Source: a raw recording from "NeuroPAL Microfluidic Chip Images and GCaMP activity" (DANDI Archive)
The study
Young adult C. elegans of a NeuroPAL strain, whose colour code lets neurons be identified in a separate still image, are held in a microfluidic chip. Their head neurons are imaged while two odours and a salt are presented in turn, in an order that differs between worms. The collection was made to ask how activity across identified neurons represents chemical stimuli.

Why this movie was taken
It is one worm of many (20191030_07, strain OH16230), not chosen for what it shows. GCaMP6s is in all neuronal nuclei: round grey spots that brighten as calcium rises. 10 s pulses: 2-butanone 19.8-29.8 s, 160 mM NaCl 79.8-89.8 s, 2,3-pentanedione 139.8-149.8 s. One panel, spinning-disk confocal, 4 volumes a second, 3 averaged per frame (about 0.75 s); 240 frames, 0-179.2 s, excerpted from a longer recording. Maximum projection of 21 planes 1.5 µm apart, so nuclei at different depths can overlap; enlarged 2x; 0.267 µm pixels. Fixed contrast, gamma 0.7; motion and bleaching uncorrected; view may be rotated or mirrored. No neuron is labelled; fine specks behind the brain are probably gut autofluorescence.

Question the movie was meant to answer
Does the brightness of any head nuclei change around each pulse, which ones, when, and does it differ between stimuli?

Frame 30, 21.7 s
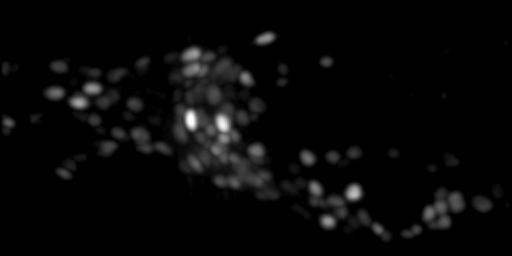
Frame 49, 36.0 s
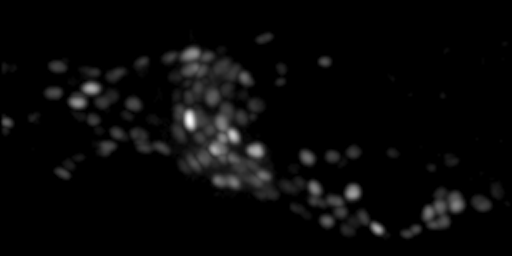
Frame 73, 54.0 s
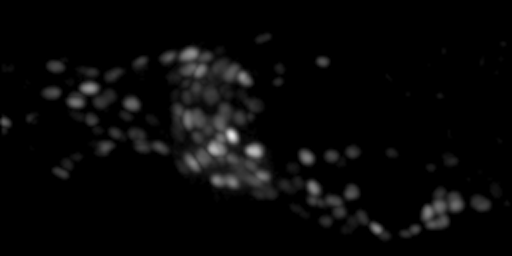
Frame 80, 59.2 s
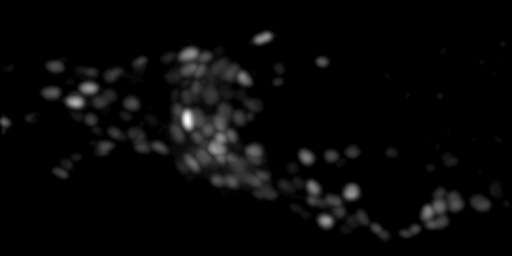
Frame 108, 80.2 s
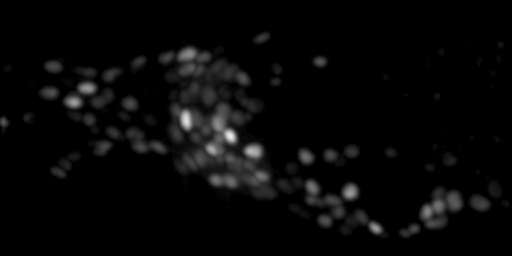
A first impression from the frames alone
One neuron reports both onset and removal, but a different edge for each chemical. Seen: strong rises at butanone onset (21.7 s) and salt onset (81.7 s), a smaller one after butanone removal, and a weak one after pentanedione removal (152-153 s). There is no comparable rise at pentanedione onset (143.2 s) or after salt removal (96.0 s), and none at several uncued state switches. Inference: neither a simple on nor a simple off sensory cell has this pattern, so it may be a convergent interneuron, a cell sensitive to flow or pressure, or two overlapping nuclei. The state also differed between pulses and could gate it.

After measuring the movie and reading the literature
One spot answers some chemical onsets and removals
In one of six worms, a single bright spot in the head rose when butanone or salt arrived and again when butanone, and weakly pentanedione, was taken away, and not otherwise, but a flattened view cannot show whether it is one cell or two.

What decides this finding could not be tested: whether the spot is one cell. That needs the 3D volumes, NeuroPAL identity and repeated pulses. What can be said is about one spot in one worm of six.

The spot itself is real. Of 91 spots screened, this one is quiet for most of three minutes, brightens fourfold within two to three seconds of butanone and again of salt, makes a second peak just after butanone leaves and a weak one after pentanedione leaves: four of six pulse edges, each presented once. Pentanedione arrival changes it by -0.4 units and salt removal gives smooth decay. In quiet segments nothing exceeds 2.9 units per 2.25 s, against about 60 at the large edges. Neighbours flip state several times and the spot ignores them. The butanone-removal peak rises 18 units above the extrapolated decay, which salt removal does not do, although the fit undershoots later.

Flow or pressure is unlikely if each edge is a valve switch, because two of six gave nothing; there was no buffer-only control. State or order effects on which edge responds cannot be separated from the chemical.

The maximum projection could have produced the mixed pattern. Projection along 21 planes lays left and right partners over each other in side view, and a second spot in this animal visibly changes shape between pentanedione and salt. Three-volume averaging limits timing to 0.75 s but cannot create rises; the excerpt leaves out only other times. For N, the difference images nearly coincide (0.99, 0.95, 0.91, 0.85), which speaks against two separated cells, while a small unexplained shift at pentanedione removal speaks for them. The direct butanone-removal image matched at only 0.65 because of a bright neighbour.

None of the five other movies has the full pattern. Four contain partial ones, two with salt onset plus butanone removal and two with salt onset plus a weaker odour onset. In other6, with the sides apart, one side's spot combines edges, the best hint for one cell. In other2 separate spots carry separate parts, the best hint for overlap. None was matched by identity.

The nearest paper opened, PMC4577979, shows AWA answering odour addition and AWC, ASE and AWB answering removal; AWB can use either edge depending on dose, and ASEL and ASH answer salt increase. What remains new would be an edge that depends on the chemical in one cell. The source papers could not be opened and may already plot these cells. I put overlapping sensory nuclei at about 55%, one multi-edge sensory neuron at about 25%.

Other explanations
1. One sensory neuron with chemical-specific edges, perhaps with input from other sensory cells (about 25%). For: coinciding images, flat baseline, latency about 1 s, partial match on one side in other6. Against: 0 of 5 other worms have the full pattern; small unexplained shift at pentanedione OFF.
2. Convergent interneuron (about 12%). For: mixed edges. Against: no rise above 2.9 in quiet segments, independent of surrounding state cells; first-layer interneurons could still do this.
3. Flow or pressure (about 3%). For: no buffer-only control was available. Against: if every edge is a valve switch (inferred), salt OFF and pentanedione ON gave nothing.
4. State gating as sole cause of the edge choice (about 5% with order and adaptation effects). For: three pulses, three state histories, one fixed order; butanone came near a switch, so gating or order cannot be separated from chemical identity. Against: salt and pentanedione both arrived while the rear pair was bright, yet only salt gave ON.
5. Motion or focus: rejected for the large rises; for the weak pentanedione OFF, blur from a nucleus at another depth is not excluded.

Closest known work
Nearest opened: PMC4577979 (passages). For benzaldehyde, AWA answers addition while AWC, ASE and AWB answer removal, AWB partly through AWA. Same: opposite edges across sensory cells, secondary recruitment. Differs: another odour, one named class at a time, no salt-versus-odour comparison in one cell. Left as new, if one cell: the edge changing with the chemical (both edges for butanone, onset for salt, removal for pentanedione).
PMC8600271 (opened, passages): AWC-ON currents of opposite sign at butanone addition and removal, AWC-OFF the same for pentanedione; AWB calcium rises at low isoamyl alcohol and on removal of high. Same: OFF to butanone and pentanedione; one cell type answering ON or OFF. Differs: AWC calcium falls at odour ON; edge depends on dose there.
PMC13690342 (opened, passages): NeuroPAL imaging with 1-octanol, ASH and AWB ON, AWC OFF; cites Lin et al. 2023 (not opened) for broad tuning. Differs: one odour, identified cells.
PMC8429449 (opened, passages): salt increase in ASEL and ASH, decrease in ASER. Same: salt ON.
PMC8814005 (abstract only): AIB falls at ON, rises at OFF. Differs: here ON is a rise.
PMC13661047 (abstract; text query found no match): ON and OFF sensory clusters with bacterial stimuli.

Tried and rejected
- Drift, frozen frames: not the cause.
- Butanone OFF as a shoulder of the ON decay: rejected, +18 residual and none for salt, with an imperfect fit.
- Bleed from the neighbour (235,136): dominates the raw butanone-OFF difference image at lower right (r only 0.65 with the ON image), but the N disc peaks at 32.25 s and falls while that neighbour stays bright.
- State switch as trigger: rejected by a flat trace at uncued switches.
- Splitting N into upper and lower halves: both rise at all four edges (upper 57, 10, 51, 7; lower 57, 8, 62, 9), a slightly lower balance for salt and pentanedione OFF; does not prove or exclude two cells.
- Identification by position: abandoned, orientation and roll differ among worms.
- Lin et al. 2023: the PMC id tried was an unrelated paper.

